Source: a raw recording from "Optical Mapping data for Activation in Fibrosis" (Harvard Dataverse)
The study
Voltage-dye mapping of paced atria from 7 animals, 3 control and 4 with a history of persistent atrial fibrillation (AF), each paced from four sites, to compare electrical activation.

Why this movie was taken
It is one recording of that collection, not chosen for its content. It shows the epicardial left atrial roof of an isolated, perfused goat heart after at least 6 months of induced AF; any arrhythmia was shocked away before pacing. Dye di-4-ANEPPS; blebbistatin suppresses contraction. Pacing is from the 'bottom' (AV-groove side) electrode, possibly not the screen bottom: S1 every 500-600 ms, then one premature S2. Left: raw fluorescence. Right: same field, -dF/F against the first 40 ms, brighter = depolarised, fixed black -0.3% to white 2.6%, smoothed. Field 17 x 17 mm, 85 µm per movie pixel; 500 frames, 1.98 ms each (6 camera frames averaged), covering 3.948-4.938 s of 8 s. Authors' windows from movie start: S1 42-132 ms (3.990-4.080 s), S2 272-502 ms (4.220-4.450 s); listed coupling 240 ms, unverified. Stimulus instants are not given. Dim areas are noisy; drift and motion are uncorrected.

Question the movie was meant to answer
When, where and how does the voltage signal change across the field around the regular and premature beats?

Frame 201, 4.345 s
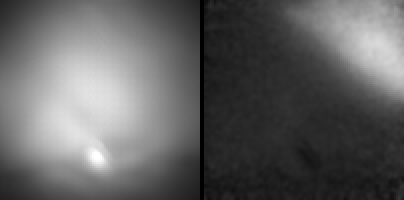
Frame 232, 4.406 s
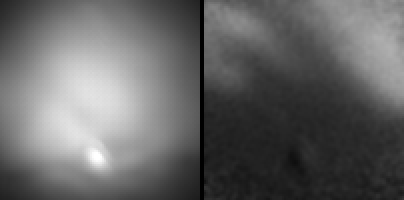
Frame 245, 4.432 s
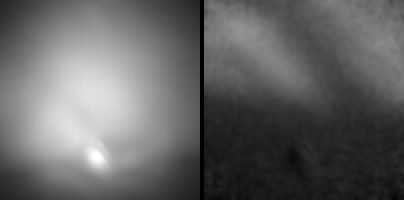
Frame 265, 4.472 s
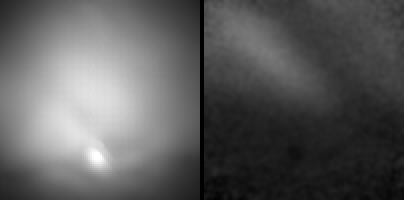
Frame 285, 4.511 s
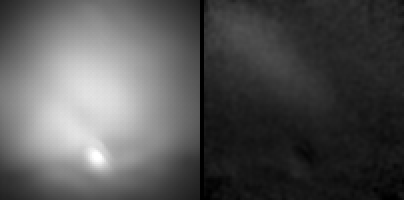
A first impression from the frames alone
Tissue with the longest local recovery time gives the most reduced S2 response. Seen and measured in the notes: the first band is re-excited roughly 290 ms after S1 and reaches about 85% of its S1 signal. The second band is re-excited later, roughly 310-380 ms after its S1 upstroke depending on position, yet reaches only about 60%, appears modestly shortened, and its ridge slows as it advances. Simple incomplete sodium-channel recovery predicts the reverse: longer rest should restore the response. Inference: the reduction probably comes from something other than local prematurity, such as fewer layers recruited, layers activated at very different times, poor source-sink matching for the reversed direction, or a hidden earlier S2 activation below the surface that left cells refractory.

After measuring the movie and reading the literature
Late-activated, longer-rested atrial strip responds more weakly to early beat
In one early beat in one goat atrium with a history of fibrillation, a strip of tissue excited very late, after more rest than its neighbour, gave only about 60% of its regular-beat optical signal while the less-rested neighbour gave about 82%; the cause was not tested.

The comparison holds for one premature beat in one of six movies. The mechanism is untested: no depth recording, no direct pacing of the strip, and only one S1 and one S2.

In this goat heart with a history of persistent AF, the regular beat lights two oblique bands of left atrial roof almost together, at about 100 ms. The premature beat separates them: the upper-right band fires at about 384 ms, the second at 451-473 ms from its north-western end. The second has waited 352 ms since its last activation, the first 285 ms, with nearly equal regular-beat durations. Yet its peak is 0.60 of S1, against 0.82. All 2153 selected second-band pixels lie beyond the first band's 95th percentile for interval and below its 5th for ratio, though these are correlated pixels of one event. Looser masks narrow the gap to 0.57-0.59 against 0.76-0.78, or 0.56 against 0.66 when dim rims are included.

The title's general rule fails. Tissue near the bright spot has the shortest interval, 246 ms, and the deepest loss, 0.36; ordinary incomplete recovery may act there. The second band's long interval is itself produced by late arrival.

Two proposed causes are unlikely. Widely staggered layers should lengthen the response; it is not longer. A hidden earlier activation should leave a bump; none above 0.014% is seen, against about 0.7% missing. Motion fits leave ratios of 0.50-0.66, but the fit inside the band is weak.

Three accounts remain. Partial recruitment of layers or strands by a rerouted front (35%) fits the north-west and west, where the upstroke narrows. It was not supported in the core, where the rise went from 28 to 30 ms and slope fell with amplitude; that favours weak excitation of all cells (30%). Optical mixing (25%) certainly deserves weight: at S1 every neighbour is depolarised and adds light. Deconvolution with assumed kernels leaves the core and south-east at 0.62-0.67 against 0.87-0.93 in the first-band core, but nearly explains the west rim. The true kernel is unknown.

No other movie repeats the geometry. Two of five show a weak trend in the same direction, three do not; two recover to a median 0.98-0.99 by 242-252 ms.

The source paper, PMC8496790, describes in its Fig 6 caption a new 45-degree block line at a bottom-paced premature beat, probably this recording; I found no amplitude analysis. Human mapping has already linked aberrant extrasystoles to layer asynchrony without a correlation with prematurity. What is left as new is a single amplitude comparison whose cause this recording cannot settle.

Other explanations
1) Uniformly weak excitation: weak source, or slow recovery of excitability beyond repolarisation (~30%). For: core slope and amplitude fall together, core rise not narrower, early zone also depressed, front slows. Against: ~180-210 ms after repolarisation, narrower rise in NW and W, median 0.98-0.99 at 242-252 ms in 2 of 5 other hearts. Untested: direct pacing.

2) Optical mixing (~25% as main cause; likely contributor). At S1 all surroundings are depolarised and add scattered light; at S2 not. For: 0.04-0.16% B1-timed hump in B2; every deconvolution raised B2 ratios; the W rim reaches 0.69-0.88 and is largely explained. Against: leak subtraction leaves 0.61-0.65, deconvolution leaves core 0.64-0.67 and SE 0.62-0.67 against B1 core 0.87-0.93. Kernels were assumed, so this is bounded, not excluded.

3) Motion or drift (~5%). A centroid estimate (up to 0.12 px) would lift NW to 0.80 and W to 0.82, but core 0.70, SE 0.60; it is contaminated by nearby voltage signal. Gradient fits at the spot give <=0.025 px. A texture fit inside B2 gives 0.02-0.06 px and corrected ratios 0.50-0.64, but explains little variance (R2 <=0.08), so it is weak evidence.

4) Layers activated at very different times (<5%): area ratio (0.43-0.59) is not above amplitude ratio, APD not longer, rise not materially broader.

5) Hidden earlier S2 activation (~3%): plume-timed bump in B2 is -0.015 to 0.014% against ~0.7% missing. Optically silent depth remains untested.

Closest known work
Nearest: PMC8496790 (opened, source): same hearts, premature slow conduction and a new 45-degree block line. Left as new: the lower optical amplitude beyond the line despite a longer local interval, in one event.
PMC7074567 (opened in part): human right atrium; extrasystoles raise endo-epicardial asynchrony up to 130 ms, no correlation with prematurity, largest in highly aberrant beats. Same idea that route matters; different chamber and method, no amplitude result found.
PMC9390318 (opened in part): programmed extrasystoles increase asynchrony and block; no optical amplitude.
PMC4400155 (opened in part): rabbit ventricle, optical upstroke is depth-weighted plus lateral scatter; supports the mixing rival.
PMC7047215 (opened in part): model, epicardial fibrosis raises layer dissociation in AF; no S1-S2 amplitude test found.
PMC4164003 (search abstract only): photon scattering distorts optical upstrokes.

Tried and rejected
Saturation: none. Longer S1 duration in B2: rejected, APD80 near equal. Mask selection on S2 amplitude: checked, gap narrows but stays. Claim that the S2 rise is narrower throughout B2: my own, rejected after a matched-baseline test. Centroid motion: contaminated, replaced by gradient fits. Falling baseline: difference survives local-baseline and step measures, though NW and W approach B1 at the shortest step. Deconvolution narrows the gap and removes most of it at the W rim. Whole-field rule 'more rest, less response': rejected.

Projection, averaging, excerpting: 6-frame averaging and smoothing treat both beats alike and cannot make a 65 ms delay, but blur upstrokes. Depth and lateral projection of light could contribute and may explain part of the loss. The excerpt holds one S1 and one S2, so beat-to-beat repeatability is unknown. 8-bit fixed scaling without clipping cannot cause it.

